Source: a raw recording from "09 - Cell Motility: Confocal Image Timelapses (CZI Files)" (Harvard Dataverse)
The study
Cells with a constitutive red reporter were imaged hourly in hydrogels (3D culture inferred) under three conditions: Control, Stiff and CondMed, inferred to mean untreated, gel stiffening and conditioned medium. Each had three gels with three fields per gel, in four sessions (labelled 2-12, 15-24, 37-45 and 65-74 h). Species, cell type and gel composition are not stated.

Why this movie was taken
It is one of many recordings made to track cell motility; nobody chose it for what it shows. It is Control, gel 3, field 1, hours 15-24: 10 frames, 1 h apart; what hour 0 marks is unknown. Confocal, 10x/0.30; each panel shows the same 639 µm field, 1.07 µm/pixel. Left, grey: red reporter, maximum projection of 27 planes (nominal step 5.67 µm), so depth is lost. Right: the same signal in red over brightfield (grey, middle plane only), used by the authors to track gel drift. Drift is uncorrected: motion shared by the whole field is gel or stage drift. Cells can brighten or fade by entering or leaving the imaged depth, and lack of red does not mean lack of reporter. Display contrast is fixed within the movie; the brightest parts saturate. Large round brightfield outlines are unidentified.

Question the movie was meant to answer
Do cells in the control hydrogel change position or shape over these hours, beyond any motion shared by the whole field, and do they differ from one another?

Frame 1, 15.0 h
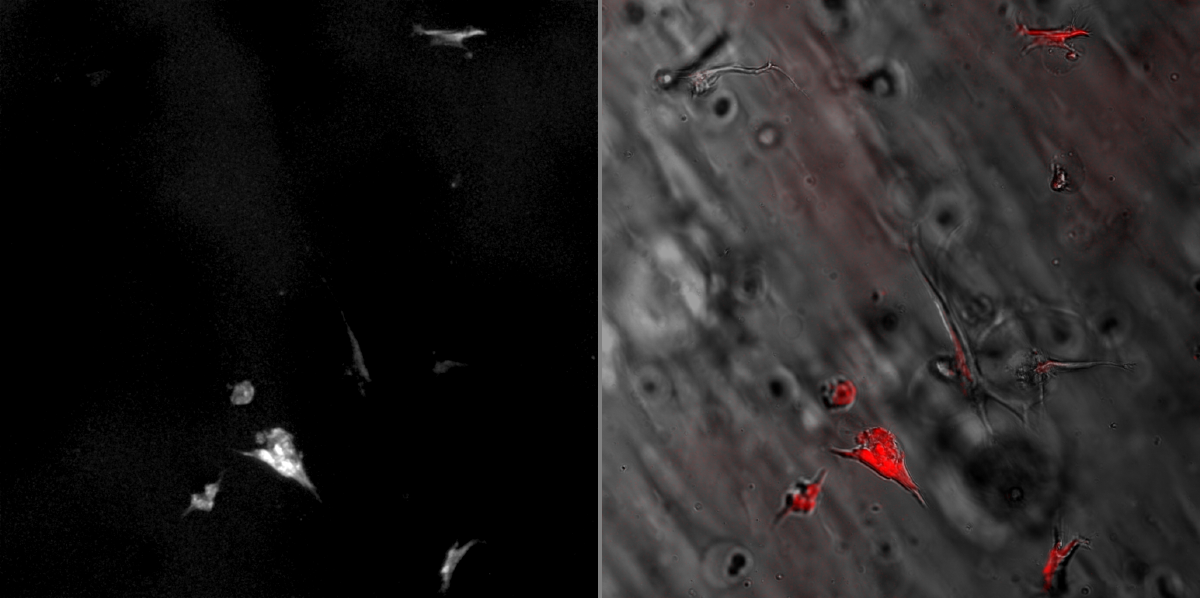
Sparse cells carrying a constitutive red reporter are held inside a hydrogel, and most have already spread or polarised. In other 3D gels, cells extend actin-rich protrusions, grip the matrix through integrins and pull with actomyosin. To advance, they must squeeze through the mesh, deform it or cut it with proteases, so a cell can probe actively for hours without moving its body. Hourly images of this control gel will show whether cells reshape or relocate beyond shared drift.

The cells already differ. Near the gel's large dark round outline, a spindle cell tapers into a thin process that brightfield traces well beyond its reporter-filled part, which suggests strong polarity. A neighbour is small and dim with one pointed arm. The brightest body, about 80 µm long, sends out two tapered arms from a lumpy mass; it may be one large cell or several in contact, since the projection merges depths. Beside it, a cell roughly 25 µm across is rounded, perhaps not yet spread, detached or preparing to divide. At the upper edge, a branched, elongated cell lies along a different axis, so the cells share no obvious orientation. An extended cell in brightfield has almost no reporter signal, so brightness probably reflects expression or depth as well as cell state. One frame cannot show who is migrating.

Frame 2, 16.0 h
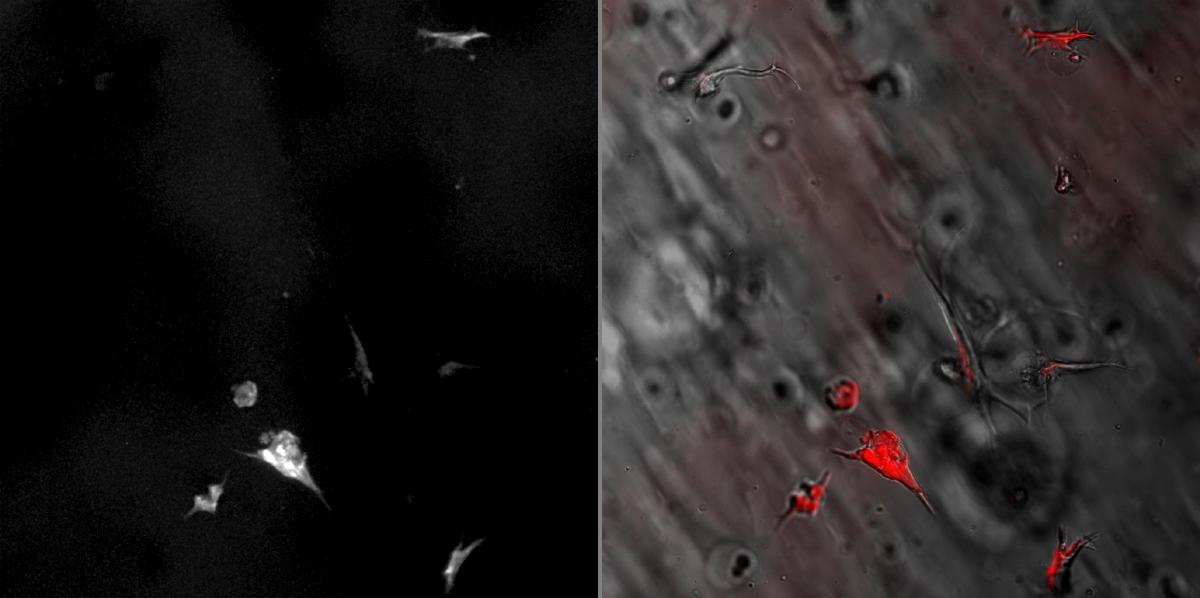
The cells are remodelling their protrusions while their bodies stay largely anchored in the gel. Bodies and background structures shift together by roughly 4-5 µm, so most of the apparent displacement is shared drift. Beyond that, the brightest cell or cluster pushes its lower arm about 8 µm further into the gel, ending in a thin tip. Its other arm changes little, while its lumpy upper surface is rearranged. Actin assembly probably drives this extension while adhesions hold the body in place; whether the tip has gained enough grip to pull the body forward is not yet visible.

Beside the large dark outline, the small dim cell shows reporter further along its pointed arm, although the brightfield tip reaches no farther and looks fainter. Every cell and the gel haze brighten a little this hour, so a faint arm may simply be easier to detect; cytoplasm filling the arm or a shift in depth could also explain it. The rounded neighbour stays round and undivided, moving only with the gel, so there is no sign of spreading or division yet.

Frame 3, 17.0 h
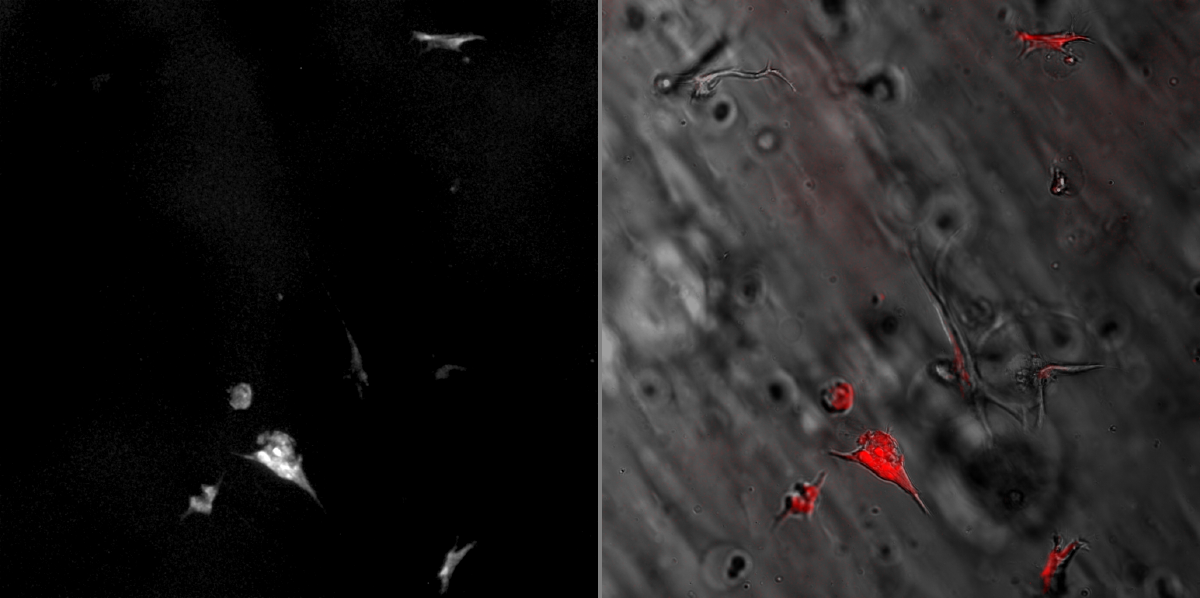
The branched cell at the upper edge shifts its contents from one end to the other, and the small dim cell withdraws its arm. In the branched cell, the half bearing fine spikes dims by about a quarter while the opposite half brightens by about as much, moving the centre of its reporter by some 6-7 µm inside an outline that hardly changes. Cells and haze elsewhere dim this hour, so the gain at one end belongs to this cell: cytoplasm has probably flowed along it, or the cell has tilted.

Beside the large dark outline, the small dim cell's sharp brightfield tip lies roughly 15-20 µm closer to its body after allowing for about 5 µm of shared drift, while the body stays put. Weak tip adhesion with actomyosin pulling the arm back would explain this, but a faint trace continues beyond the tip, so tilting could contribute. Its reporter-filled part also looks shorter, which the general dimming may account for.

The brightest cell or cluster keeps its lower arm without lengthening it, so last hour's extension has paused without pulling the body along. The rounded cell remains undivided.

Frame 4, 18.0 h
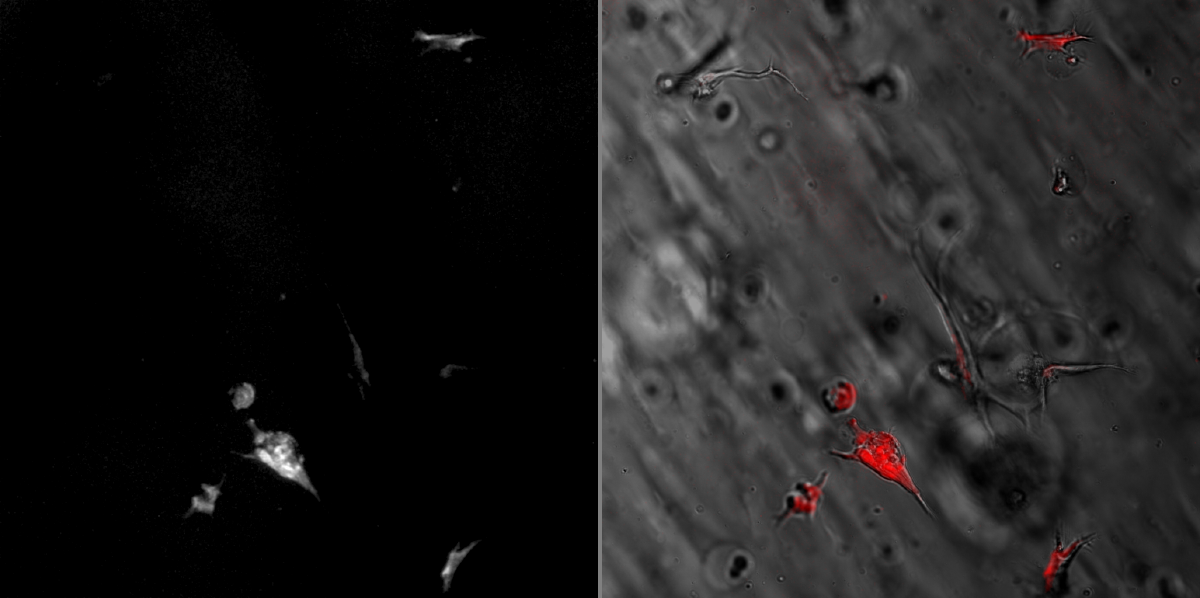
The brightest cell or cluster opens a new direction of exploration. From its lumpy upper surface it pushes out a stubby, blunt-ended arm about 20 µm long, well beyond the roughly 2 µm of shared drift, while its lower arm and main body hold position. Local actin assembly probably drives it, with the older arms acting as anchors. The arm points toward the rounded cell but stops about 10 µm short in projection. This may be chance, and neither contact nor attraction is shown. If this is a cluster, one member could be spreading outward.

The small dim cell reverses last hour's withdrawal: its brightfield tip reaches about 20 µm further out, back near its earlier extent, while its reporter-filled part barely lengthens and the body stays put. Extension after retraction fits a probing arm, with depth changes possible. The compact cell with two opposite arms, beyond the brightest cell, has grown a short lobe beside one arm. The spindle cell's process shows more continuous reporter without clearly reaching further, even though cells across the gel are dimming. The rounded cell neither spreads nor divides.

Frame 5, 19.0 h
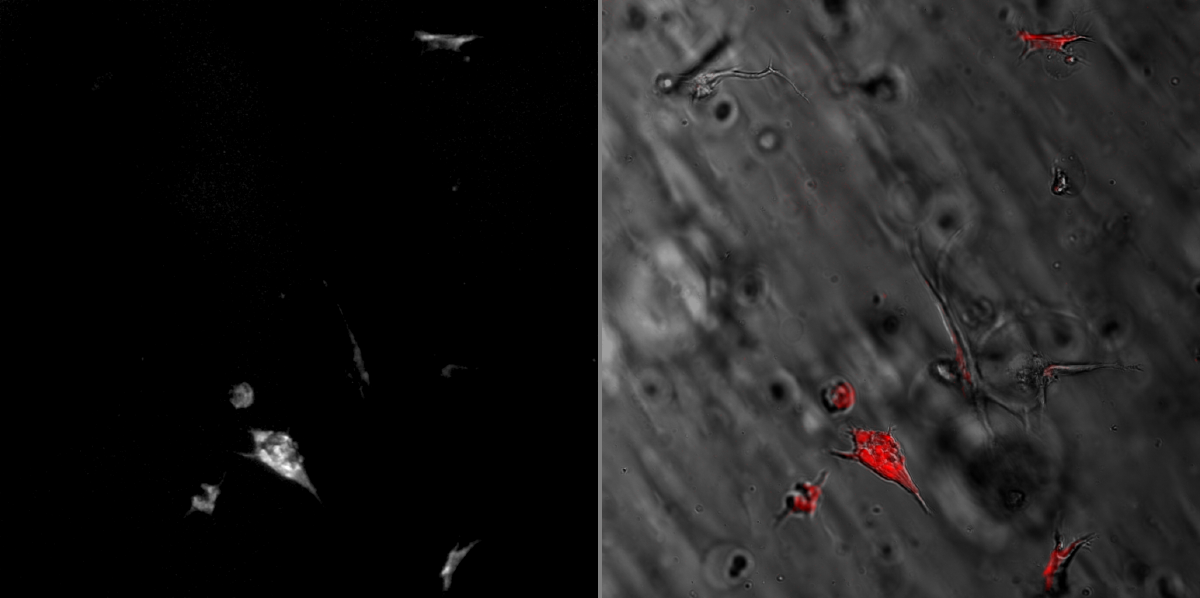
The brightest cell or cluster takes back most of the blunt arm it sent out last hour. Drift is below half a micrometre, yet the tip sits roughly 10 µm closer to the body, the arm has become a broad, wedge-shaped corner, and short fine spikes now edge the upper surface. Weak adhesion at the tip followed by actomyosin retraction, or spreading of the arm's base into a wider front, could explain this. The gap to the rounded cell has roughly doubled to more than 20 µm, so nothing supports a reach toward it. The lower arm and body hold their place, consistent with anchorage there.

The small dim cell, in contrast, extends for a second hour: its sharp brightfield tip reaches about 10-15 µm further and now forks slightly beyond its earlier extent, while its body has not followed. Its reporter does not show how far cytoplasm fills the arm, because signal from every cell is still falling and a thin, weakly labelled arm drops out first. The spindle cell shows a clearer reporter spot far along its process, from cytoplasm or depth change. The rounded cell is still round and undivided.

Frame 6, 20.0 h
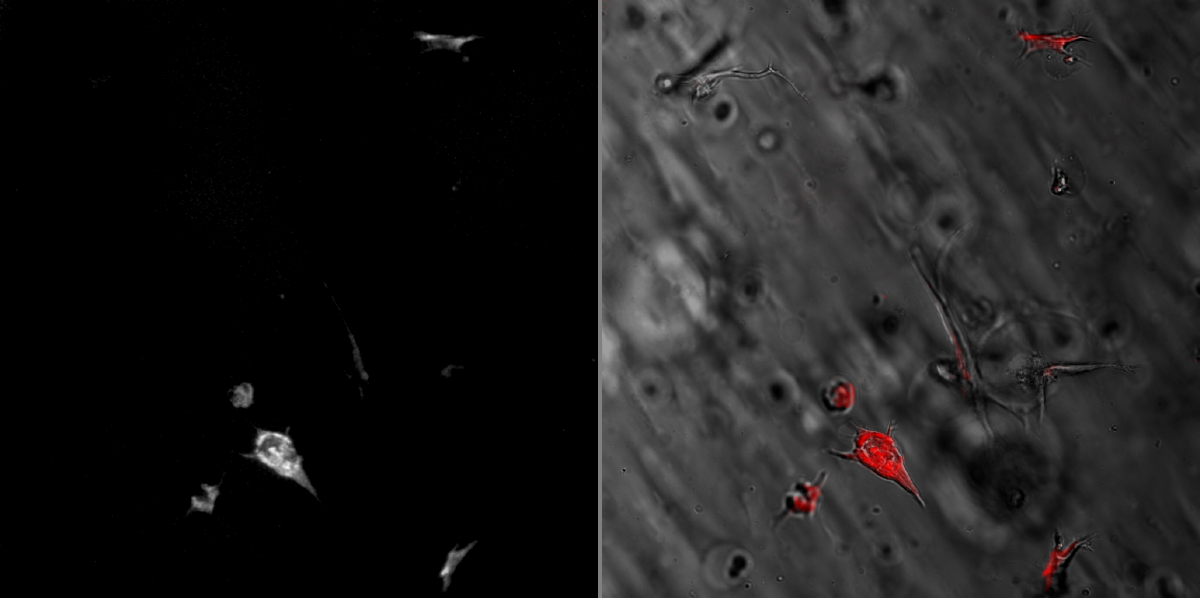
The brightest cell or cluster contracts at both ends while its body stays in place. Drift is close to zero this hour, so these changes belong to the cell. Its broad upper front draws in, rounding the surface and leaving slender spikes at the corners, probably where adhesions still hold while cortical actomyosin contracts. Its lower arm, steady since 16 h, also pulls its thin tip back by about 7 µm in brightfield, so the grip there is partly released or the tip has tilted out of plane. Its other arm keeps its place. Reporter now surrounds a dimmer oval, perhaps a nucleus; that would favour one large cell, but does not settle it.

The small dim cell's two-hour advance ends: its brightfield tip falls back by only about 5 µm. Its reporter shortens too, but signal from all cells is at its weakest so far, so this need not mean that cytoplasm has withdrawn. The spindle cell's long process keeps its outline and ends at a rounded tip, so no clear retraction is visible. The rounded cell remains unspread and undivided.

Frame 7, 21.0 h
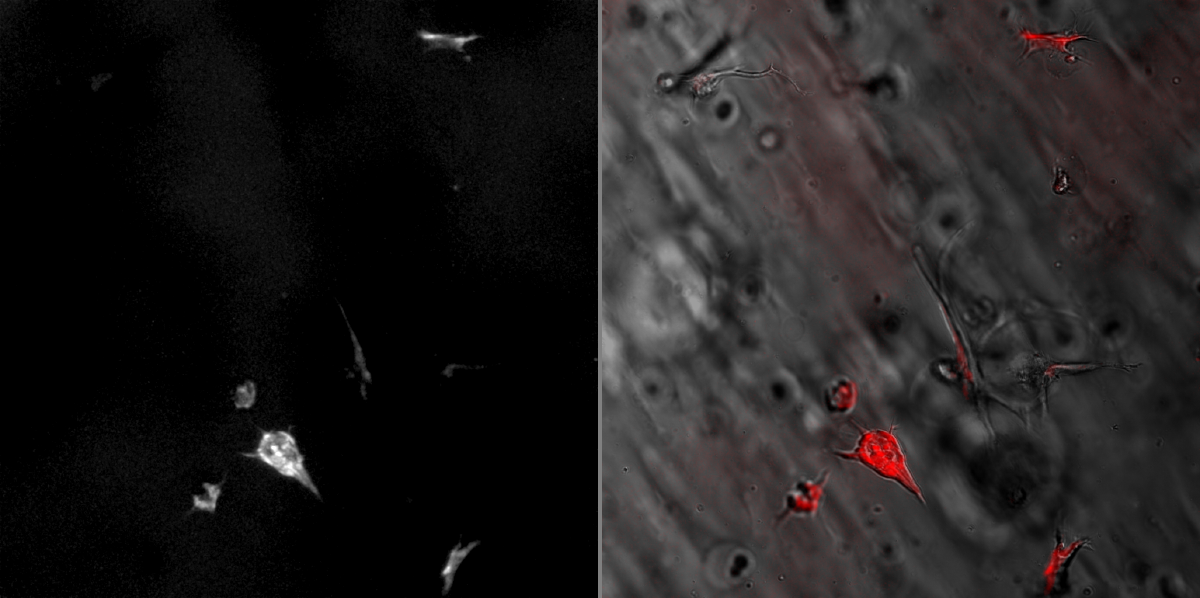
The brightest cell or cluster keeps contracting its body into a smoother teardrop, with its spikes thinned and its lower arm drawn back by about another 3 µm. Continued cortical tension against a few held adhesions would explain this, and neither end gains ground.

The cells now brighten together with the gel haze, most by a third or more, so part of any gain is easier detection. The rounded cell is the exception: its reporter hardly rises and covers a narrower area, although its brightfield outline persists. It may be losing reporter or moving out of the imaged depth; it is still unspread and undivided.

The small dim cell shows reporter about 20 µm further along its arm while its brightfield tip moves little and its body stays put. Cytoplasm is probably entering an arm that already existed, because at 16 h the body was about as bright and the arm beyond its base nearly empty. The spindle cell's process carries brighter, more continuous reporter along its nearer part, while an isolated distant fleck disappears; its brightfield outline holds, so this is not clear drainage. The elongated, nearly unlabelled cell now shows clearer faint reporter in its body, so it probably expresses weakly.

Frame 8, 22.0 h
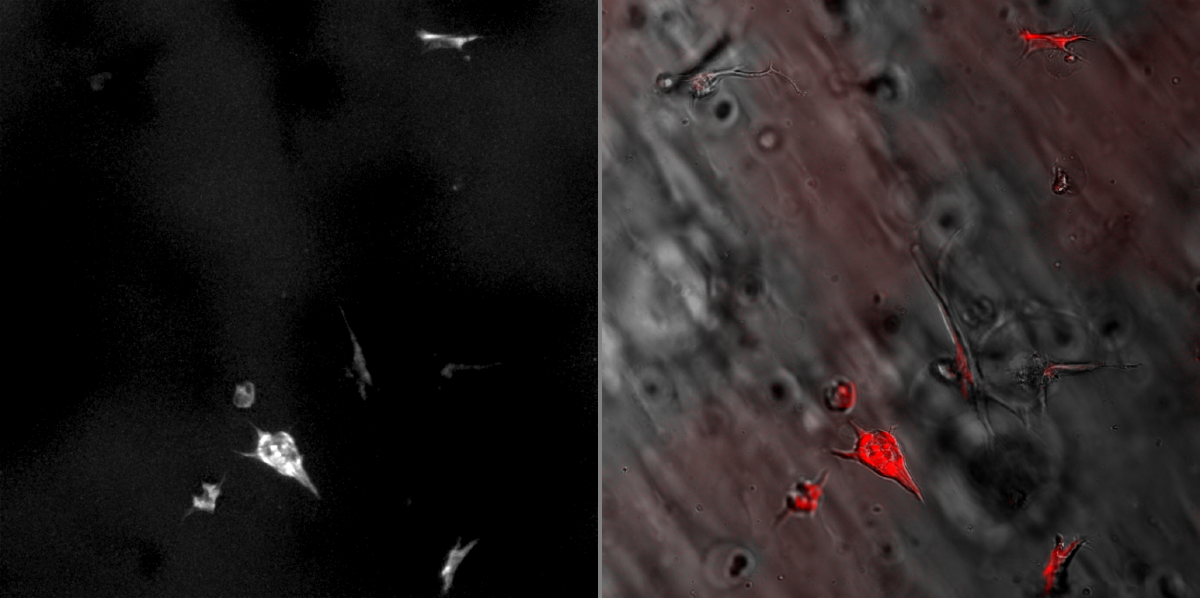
The brightest cell or cluster stops tightening and rebuilds its front at one corner. With less than 1 µm of shared drift, its body edge is drawn out into a thicker base beneath the spike nearest the rounded cell, and this spike and its neighbour reach about 5 µm further. The spike at the opposite corner fades. Cytoplasm is probably flowing into the protrusions that hold while unsupported ones are withdrawn, although the general rise in signal could make fine tips easier to see. The body keeps its place and the lower arm stays in its shortened state, so the cell gains no ground.

The small dim cell again fills more of its arm, with reporter at least 15-20 µm further while the brightfield tip holds. Its body brightens far less than the arm does, which favours filling over easier detection alone, although a depth change remains possible. The spindle cell's reporter tip changes little. The rounded cell again fails to brighten while the other cells do, and it looks slightly boxier, with a clearer dim interior spot; it is still unspread and undivided.

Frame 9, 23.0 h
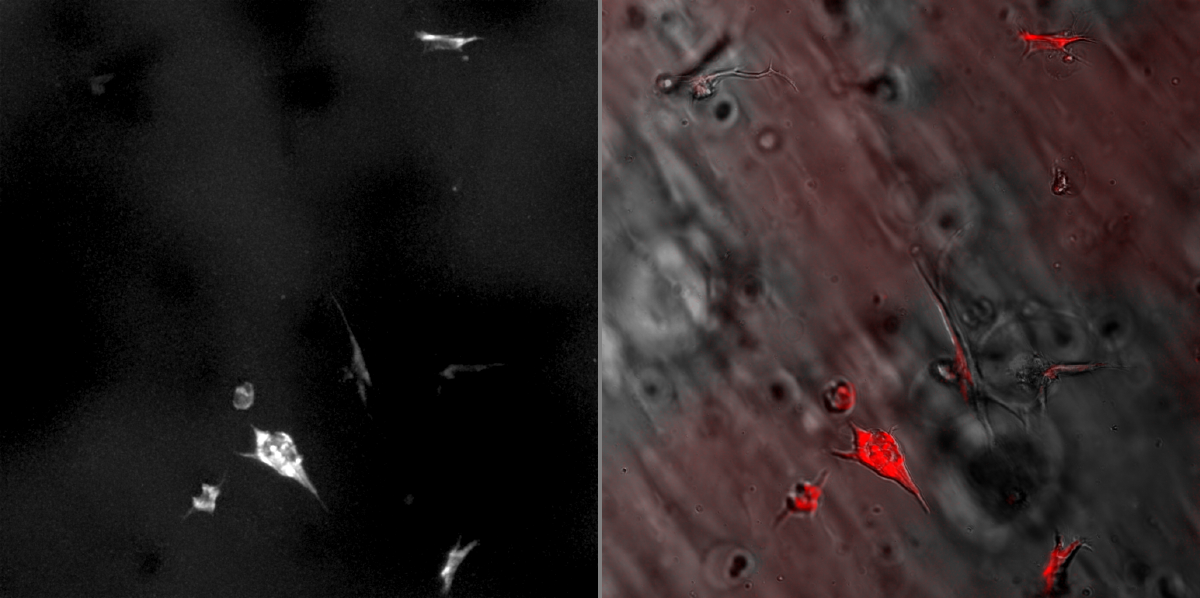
The brightest cell or cluster extends its lower arm again after three hours in which it was drawn back. Drift is close to zero, yet the arm's thin tip reaches about 10-11 µm further in brightfield, close to where it stood before the retraction, while the body does not follow. Renewed actin assembly at an anchored arm would explain this. Reporter reaches further along it too, helped by the general rise in signal. The upper front keeps its thickened corner and spikes, so the cell is stretched between opposite ends with no net advance.

The spindle cell shows reporter about 10-15 µm further along its long process, and also in a thin process at the opposite end, while the brightfield outline of the long process holds. Cytoplasm may be moving into existing processes, though depth change or easier detection could contribute as signal and haze rise.

The small dim cell gains only a few micrometres of reporter in its arm, and its fine brightfield tip fades or shortens, so its filling has slowed. The rounded cell stays unspread and undivided.

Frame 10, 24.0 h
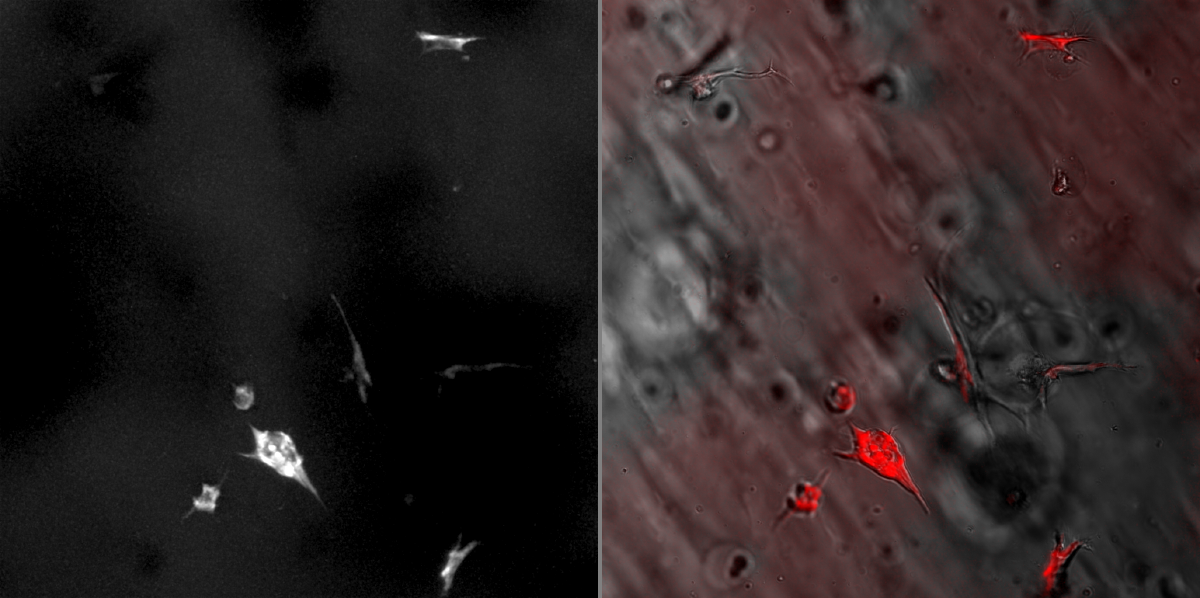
The small dim cell carries more reporter out along its arm, while the spindle cell's long process shortens, and neither body moves. Drift is near zero and most cells brighten by under a tenth, so easier detection explains little. The small cell's reporter reaches about 20-25 µm further, and its brightest patch lies further out while its body dims slightly, as expected if cytoplasm moves along the arm. Its brightfield tip is clear again about 10 µm further out, but only where it stood at 21-22 h, so this is filling more than new ground; a depth change could contribute.

The spindle cell's brightfield process ends roughly 30 µm closer to its body, leaving a small rounded object where it had ended. Reporter in the remaining far part brightens, which favours real retraction, although tilting is possible. The object may be a fragment left behind, as seen in migrating tumour cells in other synthetic gels (PMC3857815), or unrelated. The nearly unlabelled cell's fine tip shortens modestly. The brightest cell or cluster keeps its lower arm, so last hour's regrowth is held but does not pull the body forward.

Across these nine hours, cells differ in protrusion activity yet stay anchored, and the rounded cell never spreads or divides.

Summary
Cells in this control gel extend and withdraw protrusions while their bodies stay anchored. In another synthetic gel, dermal fibroblasts elongate, attach, move the body and release the rear (PMC3857815); here only protrusion and retraction are visible, and neither actin nor adhesion was imaged.

The brightest cell or cluster lengthened its lower arm at 16 h, sent out a blunt upper arm at 18 h and lost most of it by 19 h. At 20-22 h it drew its lower arm back by about 12 µm as its body rounded into a teardrop, then regrew the arm by about 11 µm at 23 h.

The small dim cell withdrew its arm tip at 17 h, re-extended it by 19 h, then filled that arm with reporter from 21 to 24 h. The branched cell at the upper edge shifted its reporter toward one end at 17 h. The spindle cell's long process shortened by about 30 µm at 24 h. The rounded cell neither spread nor divided.

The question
Partly. Cells change shape and differ from one another, but bodies stay within about 2-3 µm of their starting positions after net shared drift of about 4 µm is removed. Arms change by 10-30 µm between some hourly frames. Cells in one more field of this gel and in two other control gels also mostly held their places.

Signal from cells and haze falls together from 16 to 20 h and rises to 24 h. The same curve appears in those other control fields, so it is probably an imaging or session effect; faint arms seem shorter or longer with it. Brightfield changes and differences between cells are safer evidence. Projection hides movement in depth, hourly sampling misses brief events, and one field cannot represent the control condition.

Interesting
1. The small dim cell's reporter travels along an arm whose brightfield tip was already near its full extent at 19 h. Shared brightening explains part of this, but at 24 h the arm fills while the body dims slightly. Moderate confidence in late filling, low in its cause; tilting could contribute. Test with a membrane marker, cytoplasmic reporter and faster, finer z-stacks.

2. The brightest cell or cluster shortens its lower arm while its body contracts, then regrows it along the same line. Adhesion at the base may survive while the tip lets go. Confident in the length change, unsure of the mechanism. Traction imaging, labelled adhesions and laser cutting would test it; a nuclear stain would show whether it is one cell.

3. The rounded cell stays unspread, and after 20 h its reporter recovers by only about 30% while other cells gain about 75% or more. It may be leaking reporter, dying or leaving the imaged depth; quiescence or confinement alone would not explain the lag. Confident in the difference, not the cause. Viability and DNA labels with deeper stacks could separate these.

